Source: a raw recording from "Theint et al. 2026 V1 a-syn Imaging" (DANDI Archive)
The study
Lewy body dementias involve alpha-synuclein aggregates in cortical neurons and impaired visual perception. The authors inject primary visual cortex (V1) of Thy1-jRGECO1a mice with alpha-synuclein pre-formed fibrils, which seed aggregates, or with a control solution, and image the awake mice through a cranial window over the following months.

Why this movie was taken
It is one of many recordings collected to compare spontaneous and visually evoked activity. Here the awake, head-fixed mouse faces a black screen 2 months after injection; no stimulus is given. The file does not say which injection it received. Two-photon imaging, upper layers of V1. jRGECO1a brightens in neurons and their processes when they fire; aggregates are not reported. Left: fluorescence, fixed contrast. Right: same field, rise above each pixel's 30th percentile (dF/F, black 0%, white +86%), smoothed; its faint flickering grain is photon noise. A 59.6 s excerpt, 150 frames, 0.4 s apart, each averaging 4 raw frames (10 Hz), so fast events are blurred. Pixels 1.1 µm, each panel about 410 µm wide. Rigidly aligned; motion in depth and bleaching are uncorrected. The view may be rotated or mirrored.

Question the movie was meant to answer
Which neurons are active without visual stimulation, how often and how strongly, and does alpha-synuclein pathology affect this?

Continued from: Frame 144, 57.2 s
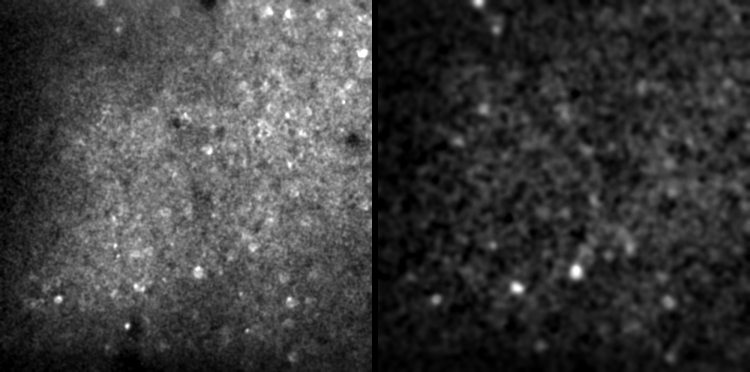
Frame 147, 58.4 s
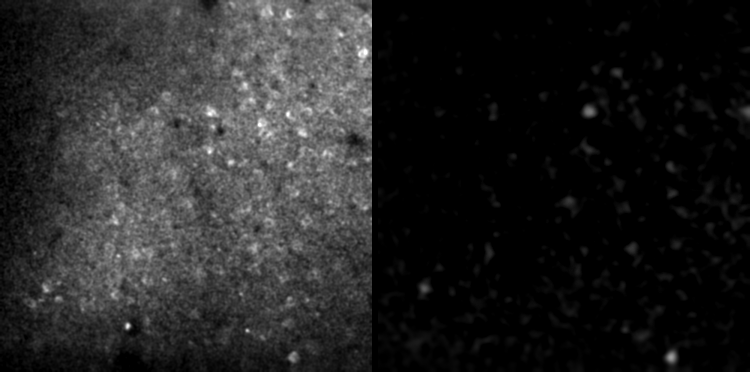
The broad neuropil rise at 57.2 s opens the tenth shared event, which recruits different neurons in turn and ends within 1.2 s. At 57.6 s neuropil is still raised and four dispersed somata fire strongly. By 58.0 s neuropil is subsiding as two others, about 260 µm apart, peak. By 58.4 s it is dark and only a few cells keep moderate or faint signal, so the shared synaptic or arousal drive has probably passed.

A peripheral neuron was faint at 57.2 s, stays at the top of the scale at 57.6-58.0 s and is still clearly active at 58.4 s, so it outlasts the neuropil. Another stays equally strong for those two frames, then fades. Given the fast sensor, both probably kept spiking for several hundred milliseconds.

The two strongest cells at 57.2 s differ: one keeps a good signal at 57.6 s before fading, while the other falls to about a quarter in 0.4 s, as expected once firing stops. The late central cell has lost about half its signal by 58.4 s.

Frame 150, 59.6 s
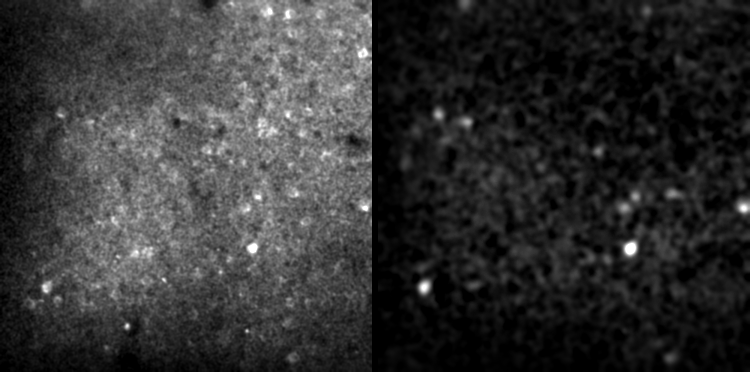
The local network falls nearly silent at 58.8 s, then builds over 0.8 s into another shared rise, cut off by the end of the excerpt. Neuropil rises modestly at 59.2 s and further at 59.6 s, suggesting gradually recruited synaptic or arousal drive, but it is still about as weak as the small rises near 40 and 45 s, so a full event is possible rather than shown. One neuron leads, strong at both 59.2 and 59.6 s; it also fired in the tenth event. Another about 57 µm away peaks first and is dimming as its neighbours join. A peripheral neuron goes from faint to strong in the last 0.4 s with its ring visible throughout, and an edge cell and a distant pair also join.

Across the minute, sparse staggered firing alternates with brief shared events recruiting overlapping but changing cells. Silent cells keep their place and contrast, so focus changes are not evident, though small ones cannot be excluded. Blurring over 0.4 s and neuropil overlap limit individual rates and amplitudes, and one mouse of unknown injection cannot show an alpha-synuclein effect.

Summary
In these Thy1-jRGECO1a neurons of upper-layer V1, spiking admits calcium and brightens the sensor, and calcium clearance dims it within a few hundred milliseconds. Facing a black screen, the network alternated between sparse, staggered firing and brief shared events. In these, neuropil brightened broadly while a selected minority of somata fired, as expected if shared synaptic or arousal-related input reached many dendrites and axons. Neuropil activity in mouse V1 is known to be coherent over at least 200 µm (PMC5519560).

Ten such events raised neuropil by about 9-17%: near 7.6, 13.2, 14.4, 16.4, 21.2, 33.6, 35.2, 50.4, 54.4 and 57.2 s, each subsiding within about 1-2 s. The strongest was at 21.2 s. Neuropil was lowest for longest from 22.4 to 29.2 s, and only weak rises of about 5-6% occurred between 36 and 50 s. Another rise began at 59.2 s. Membership varied, and some neurons fired late, such as the saturated cell at 50.8 s. Silent cells kept their place and contrast, so changes of focus do not explain these onsets and collapses; small ones cannot be excluded.

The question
The movie answers partly. It shows that V1 neurons fire without visual stimulation, mostly sparsely: a few somata at 0.0 and 22.0 s, and about six to nineteen over the frames of each shared event. More somata were active together than independent firing at the same rates would give. Some sites recur: one central neuron took part in seven of the ten events, against two or three expected by chance, and one peripheral soma signalled at 12.8, 22.0, 41.2-42.0, 58.0 and 59.6 s. Strong transients reach the +86% display ceiling (14.4, 50.8, 59.6 s), so their true peaks are not visible. Spike rates cannot be read, because frame averaging blurs bursts and neuropil overlaps the somata. The alpha-synuclein question is not answered: the injection is unknown, aggregates are invisible and there is no matched comparison.

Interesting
1. Shared events come in groups (13.2-16.4, 33.6-35.2 and 54.4-57.2 s) separated by longer lulls. This could reflect slow changes in arousal or running, although in darkness only 28% of V1 excitatory neurons responded to locomotion in another study (PMC5030095). Confidence is low to moderate, with ten events and no behaviour. Test: record pupil, running and face movement, and correlate them with neuropil over longer sessions.

2. Neuropil and somata sometimes separate. At 12.8 and 53.6 s several somata fired one frame before the broad neuropil rise, at 7.2 s both rose together, and at 33.6 s neuropil rose with few strong somata. Local firing may sometimes lead, and input may sometimes stay below local spike threshold. Confidence is low at 0.4 s per frame. Test: image axons and somata in separate colours with fast volumetric imaging.

3. Some neurons recur across events while others change, and recruitment can be staggered (54.4-54.8 s). Stable, strongly coupled cells with flexible partners are possible. Confidence is moderate for recurrence, low for ensembles or order. Test: track cells at full frame rate over days, compare with shuffled data, and stimulate recurring cells holographically.

